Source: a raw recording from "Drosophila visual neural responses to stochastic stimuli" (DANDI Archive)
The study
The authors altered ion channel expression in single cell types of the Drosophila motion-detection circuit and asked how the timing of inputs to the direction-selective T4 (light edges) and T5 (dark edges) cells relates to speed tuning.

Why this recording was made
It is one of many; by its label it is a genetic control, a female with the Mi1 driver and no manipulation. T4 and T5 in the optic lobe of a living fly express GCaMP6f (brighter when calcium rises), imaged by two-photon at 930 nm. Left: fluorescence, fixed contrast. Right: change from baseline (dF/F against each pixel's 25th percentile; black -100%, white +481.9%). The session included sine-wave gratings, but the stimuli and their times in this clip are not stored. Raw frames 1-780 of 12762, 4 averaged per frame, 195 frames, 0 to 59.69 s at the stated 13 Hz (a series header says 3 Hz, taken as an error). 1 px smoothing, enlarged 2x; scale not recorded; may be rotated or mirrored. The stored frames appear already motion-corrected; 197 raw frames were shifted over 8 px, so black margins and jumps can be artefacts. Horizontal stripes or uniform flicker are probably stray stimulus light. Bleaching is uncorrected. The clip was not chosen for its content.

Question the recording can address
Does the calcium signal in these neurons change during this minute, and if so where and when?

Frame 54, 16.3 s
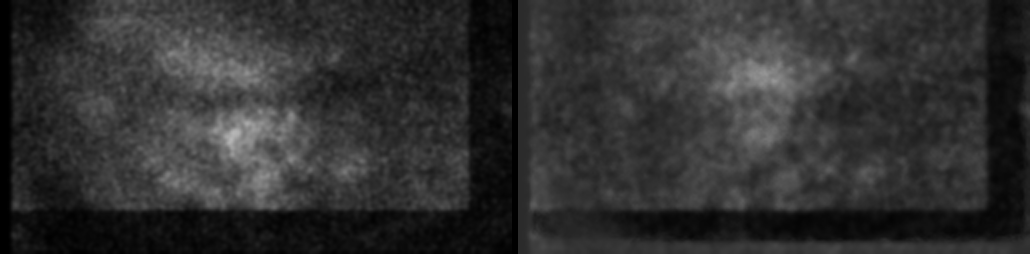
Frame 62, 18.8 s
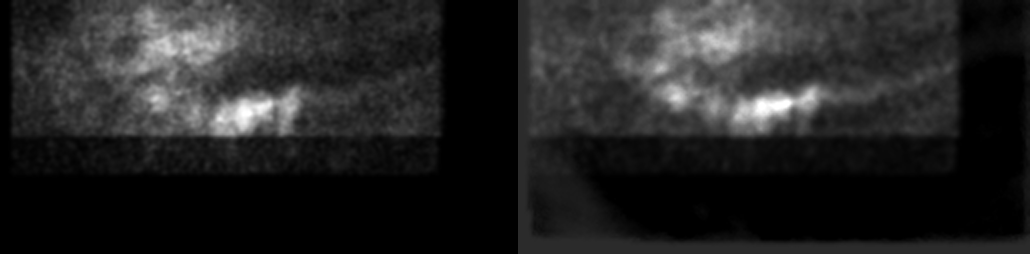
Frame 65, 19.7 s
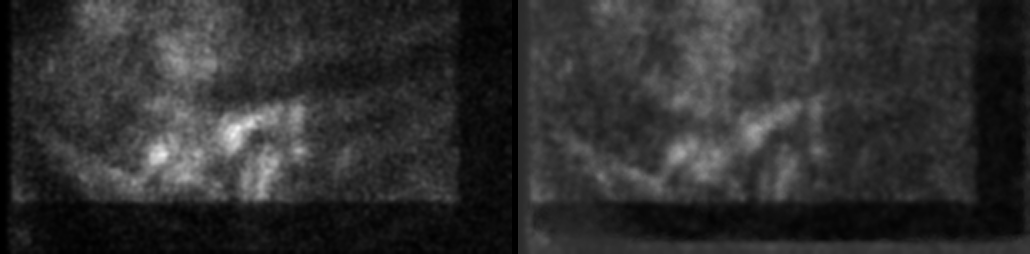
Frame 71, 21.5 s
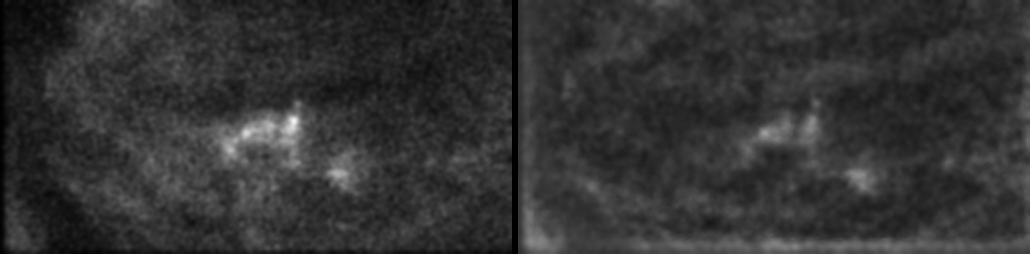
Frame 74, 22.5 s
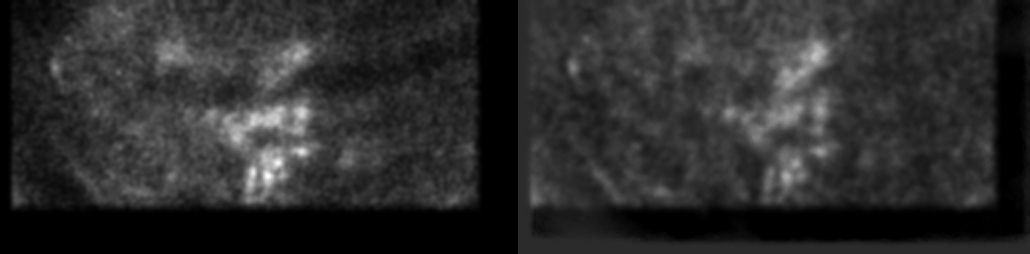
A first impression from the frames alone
The arch appears in two long blocks, each framed by a presumed light-edge and then a dark-edge passage. Frames: the arch or its diffuse form is recognisable in most sampled frames at 13.5-24.0 s and 34.8-46.5 s. It is missing or very weak at 0-12 s, 25.5-33.8 s and 47.7-51.1 s. Each block begins during or just after a passage near which background light rises in other flies (notes 4 and summary), and ends near one where it falls. A weak forked form at 54.5-56.0 s does not fit a clean switch. Inference: sustained light-dependent calcium in a few terminals, or a brain that settles at a different depth when the screen is bright. The second would be a hidden stimulus-locked movement confound. Two blocks could also be chance.

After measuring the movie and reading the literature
Fly-brain patch brightens when screen seems bright
In one fly's motion-vision centre, a small arch-shaped patch brightened in both stretches when background light in five other flies suggests the screen was bright, but part of it faded early the second time, and brain movement could still be a cause.

The test that would separate calcium from depth, a red marker or z-stack with logged luminance, could not be run. A strict test also failed: pixels chosen in the first bright epoch were not reliably brighter late in the second (excess 2.5, matched by 25% of shifted timings).

What is seen is narrower but real. Beside the dark strip, an arch is about 2.5 times as bright as its surroundings in frames 45-79 and 114-152 and nearly level in 1-44 and 80-113: 2 of 2 bright epochs in 1 fly. The first block really starts near frame 39. Background light in 5 of 5 other flies rises and falls at the same frames, and the arch follows that outside reference (r 0.58-0.68; 0 of 166 circular shifts does as well, but about 2.3 cycles is little).

The 'two long blocks' are not uniform. The left arm fades in the second block (1218 to 675), and only the right spot lasts through both (842; 919, 1070). A weak arch remains in the third dark epoch (ratio 1.43).

Calcium or movement? For calcium: a bright front moves along the layer edge over frames 107-113, most positions dim behind it, and the arch stays bright. Also, 2 of 5 other flies contain local pixels that brighten early in the held-out bright epoch above all 56 shifted timings, one of them with almost no motion; late persistence there is suggestive only (0.036 and 0.089, uncorrected).

For depth: the pattern outside the chosen pixels changes with light state in this fly (0.744 within, 0.579 across) but hardly in the five others, and rightward shifts fell in 16 bright and 2 dark frames. Well-aligned frames give the same arch difference, 2.31 against 1.20, which rules out lateral shift only. I put calcium at about 50% and depth at about 35%.

Frame averaging and black margins blur single frames and distort some ratios but cannot make a block of about 12 s; the one-minute excerpt limits the cycles.

The source paper could not be opened, and its record does not mention this. The nearest paper opened reports that control T4 and T5 terminals hardly respond to full-field flashes, while Mi1 has a sustained plateau. What may be new is one lasting spot in one fly, with cell type and cause untested. The remaining 12,000 frames with stimulus times would settle the light link; a red marker would settle the cause.

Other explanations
1. Stimulus-linked or coincident depth change (about 35% as the main cause; likely a contributor). For: outside pattern sorts by light state only clearly in this fly, gap 0.165 against -0.035 to 0.037 in five others; right shifts over 5 px fall in 16 bright and 2 dark frames. Against: ordered front; light-following pixels in rec_15983261 without gross motion, though that is another fly.
2. Unlogged moving patterns during the bright plateau (about 10%). For: brightness fluctuates and the left arm ends with a leftward front at frames 126-131.
3. Chance pairing (about 3%): only about 2.3 cycles.
4. Stray light (under 2%): the arch is local; the adjacent dark strip is 234 and 232 in the blocks, 253 and 215 outside.
5. GCaMP6f decay after an edge: too short for the right spot's roughly 12 s (established knowledge).
PROCESSING: averaging 4 frames mixes shifted frames and makes the ghost margins and blurred arches; it cannot make a 12 s block. The black margins affect the surround measure (ratios near 10 at frames 126 and 131 are artefacts), but well-aligned frames give the same split. dF/F scaling is not the cause: measurements use the fluorescence panel. There is no projection. The one-minute excerpt limits the cycles, so the two-block form could be excerpt-dependent.

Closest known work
PMC13211874 (opened): nearest. GCaMP6f in T4/T5 axon terminals with 5 s full-field ON and OFF flashes. Same: indicator, cells, bright/dark epochs. Differs: control T4 and T5 'hardly responded'; strong T4 ON responses came after blocking C2 or C3; Mi1, C2 and C3 show a transient then a sustained plateau. Left as new: at most, one small spot in one fly staying bright for two roughly 12 s epochs, with cause unresolved.
PMC7069908 (opened): review; T4/T5 inputs include low-pass cells without decay (Mi4, Mi9, Tm9), a possible sustained drive.
PMC8371135 (opened): Tm9 sustained to full-field OFF, negative to ON; concerns T5 inputs.
PMC5582866 (opened): 472 ms apparent-motion pulses; too short.
PMC6917495 (opened): T5 electrophysiology, persistent hyperpolarization; only the abstract passage returned.
PMC7318612 (not opened; abstract): z-motion artefacts corrected with a second-colour reference, the control needed here.

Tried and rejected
Tissue-outline and strip-edge tracking as a depth gauge: outline peaks jumped from 10 to 74 px, unreliable. Outside-the-arch ON/OFF index: r 0.53 with light, 0.54 with arch score (0.45 within bright frames), compatible with depth or calcium elsewhere. Cycle-to-cycle ON-minus-OFF maps: main 0.37, rec_15982781 0.67, rec_15983261 0.59, rec_15982236 0.42, rec_15982278 0.45, rec_15983109 -0.05; several looked repeatable but failed the held-out shift test. My earlier claim of clear late persistence in 2 of 5 flies was narrowed after a check.

